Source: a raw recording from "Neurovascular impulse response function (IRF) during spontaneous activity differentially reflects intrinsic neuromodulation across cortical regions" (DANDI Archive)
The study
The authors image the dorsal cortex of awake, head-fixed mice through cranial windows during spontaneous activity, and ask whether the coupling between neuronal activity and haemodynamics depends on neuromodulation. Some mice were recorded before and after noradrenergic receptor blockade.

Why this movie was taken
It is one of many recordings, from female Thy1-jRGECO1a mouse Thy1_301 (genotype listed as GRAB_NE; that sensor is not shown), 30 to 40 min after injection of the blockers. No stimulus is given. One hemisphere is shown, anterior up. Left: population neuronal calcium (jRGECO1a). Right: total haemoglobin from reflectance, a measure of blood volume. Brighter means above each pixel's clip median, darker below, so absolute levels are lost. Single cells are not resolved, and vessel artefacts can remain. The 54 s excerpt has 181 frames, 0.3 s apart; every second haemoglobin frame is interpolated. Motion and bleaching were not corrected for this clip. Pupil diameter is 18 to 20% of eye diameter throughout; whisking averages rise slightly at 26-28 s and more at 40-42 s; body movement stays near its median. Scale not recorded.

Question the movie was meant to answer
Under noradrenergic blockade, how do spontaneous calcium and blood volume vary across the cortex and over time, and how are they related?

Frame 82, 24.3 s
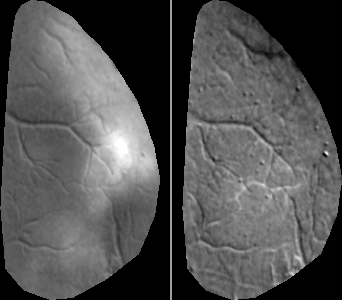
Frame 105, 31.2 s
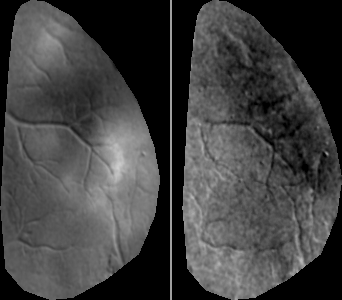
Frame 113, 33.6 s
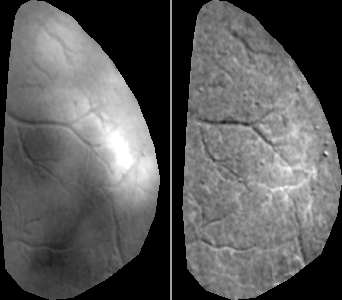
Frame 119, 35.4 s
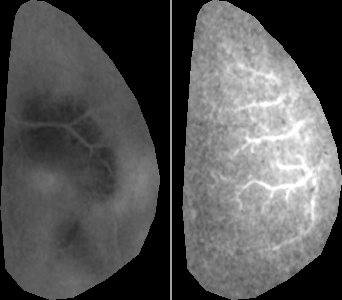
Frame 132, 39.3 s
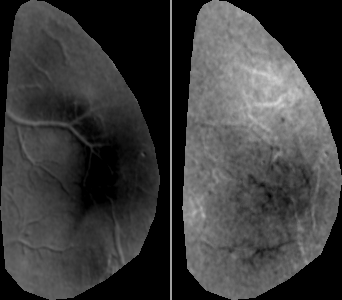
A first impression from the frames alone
Dilation and constriction sweep from posterior whisker cortex to frontal cortex over several seconds, in successive slow cycles. In three cycles the posterior whisker-edge arteriole brightens first and the frontal branches last. At 24.3-26.1 s the posterior branch is bright while a frontal branch is still dark. At 33.6 s dilation is mainly posterior, at 35.4 s the whole ladder is bright, and by 36.9 s the anterior branches dominate as the posterior one fades. At 43.2-44.7 s the posterior tree is bright and frontal cortex dark, and at 47.7-50.7 s the anterior branches hold the signal longest. Low blood volume follows the same route: posterior at 39.3-40.8 s, lateral at 42.3 s, frontal at 43.2-44.7 s. The notes treat these as separate regional responses. Together they look like one travelling phase gradient near 0.1 Hz. Vessel-to-vessel conduction or a vasomotor wave could cause it, but so could neuronal activity that itself moves from whisker to limb and frontal cortex.

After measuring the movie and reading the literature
Blood-volume sweeps mostly follow shifting brain activity
In part of this one-minute mouse recording, blood volume rises and falls first at the back of the cortex and later at the front, but across four drug-treated clips such sweeps run both ways, and neuronal activity just beforehand predicts their direction in 17 of 19 clear cases, though in only 2 of 4 in this clip.

With noradrenergic receptors blocked, blood volume over this hemisphere swings slowly, peaking near 0.09 Hz in the spectrum. The first reader saw dilation and constriction run from posterior whisker cortex to frontal cortex in three cycles. Two of the three dilations and the constriction between them are clear. Arterioles peak from 35.4 s at the back to 36.9 s at the front, then from 44.7 to 48.0 s; the trough moves from 40.0 to 43.8 s. The cycle near 25 s is too weak to order. Motion does not explain this, and frame interpolation is too short for the full delays.

It is not a standing rule. In this clip, five of nine events are ordered, four posterior first and one anterior first. Across four blockade clips from three mice, ordered events split 13 posterior first and 10 anterior first. Mouse 302 mostly runs the other way. A few like-directed events in a 54 s excerpt gave the impression of a wave with a route.

Calcium helps explain the direction, with an exception that matters: in this clip its prediction is right for only two of four ordered events. Over all four blockade clips, a response kernel learned in other mice gives the right direction in 17 of 19 ordered events and 21 of 27 of all tested. Shifting the prediction in time gives nine of 19 on average (p 0.0005). Before the 36 s dilation, calcium peaked posteriorly three seconds earlier than anteriorly; before the 42 s trough, frontal calcium fell later than posterior.

Several results go against a full neuronal account. The 47 s dilation runs posterior first although calcium peaked everywhere together, and region-specific kernels do not fix it. Amplitude prediction fails in the same mouse's later clip and in both baselines. An earlier analysis with narrower windows matched only about half of the signs, and its phase-gradient test was not above chance. A large synchronous component is also present.

A conducted vascular wave remains possible for the unexplained events, but past blood volume in the posterior neighbour added essentially nothing to held-out prediction. That test is coarse. Cause was not tested; prediction is all that is shown.

The source abstract links haemoglobin to calcium by an impulse response; the paper was unavailable. The nearest opened paper describes propagating calcium activity converted into haemodynamic patterns; propagating vasomotion is also in print. What is left is a modest event count under blockade.

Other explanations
1. Conduction between arteriole territories or a vasomotor wave. For: 42 and 47 s residuals still tilt posterior first (-1.78, -2.31). Against: direction is 13/10 across clips; adding past posterior-neighbour HbT to own HbT and local calcium changed held-out R2 by at most +0.001 and often lowered it, in 8 of 8 half-clip tests. That test uses coarse rows and lags of 1.2-2.4 s, so it is weak against fast conduction. Main cause 8%; contributor 25%.
2. Regional, nonlinear or history-dependent coupling, or imperfect haemoglobin correction of calcium. For: poor amplitude fits; the 302 residual tilts anterior first in 7 of 7 events. Against: region-specific kernels did not remove the 47 s tilt. Main cause 12%; likely contributor. Residual absorption in calcium at short lags was not excluded.
3. Systemic pressure or arousal. For: large synchronous component. Against: does not order cortex over seconds; pupil 18-20% throughout. Main cause 5%.
4. Motion, interpolation, averaging or excerpt. Motion is excluded as the slow tilt, interpolation is too short, medial rows agree in 7 of 9. Excerpting can make a few like-directed events look like a rule, and probably did. Under 3% for the delays themselves.

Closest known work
Nearest opened: PMC6284571, a commentary on widefield mouse calcium and haemodynamics. Same: propagating cortical calcium contains coactivations converted to spatially similar haemodynamics; conversion worsens when vascular signal is strong. Differs: GCaMP, 630 nm reflectance, no noradrenergic blockade, no event-wise test of HbT direction in the passages read. Left as new: that event-wise count under blockade only.
PMC12361817 (opened): 0.05-0.25 Hz vasomotion in awake mice; its introduction cites propagation at hundreds of um/s, neighbours independent or opposed. No calcium in the passages read.
PMC12159494 (opened): about 0.1 Hz travelling blood-volume waves, 0.1-0.8 mm/s, enhanced in inflamed rat cortex. Different species and cause.
PMC7758068 (opened, abstract passage only): large slow HbT oscillations and high neural-HbT coherence in NREM sleep; no sweep in that passage.
PMC11257831, PMC10581232 and PMC4988587 (Broggini 2024, Munting 2023, Matsui 2016): tried, not available; known here only from citations in checks.

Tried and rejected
Fixed direction over cycles and clips: not found, 13/10. Wider spatial calcium drive (15-120 px): R2 never above 0.46, late residual tilt stayed. Region-specific kernels: held-out r 0.55-0.85, but 47 s tilt unexplained. Motion: rejected as cause. Neighbour-HbT conduction test: no gain. Phase-gradient match: not above null. Earlier statement that baselines show no sweep: withdrawn, because baseline 302 has 10 of 19 ordered events. Not runnable: full 10 min recordings, speed in mm/s, norepinephrine signal, vessel-resolved conduction, any manipulation.

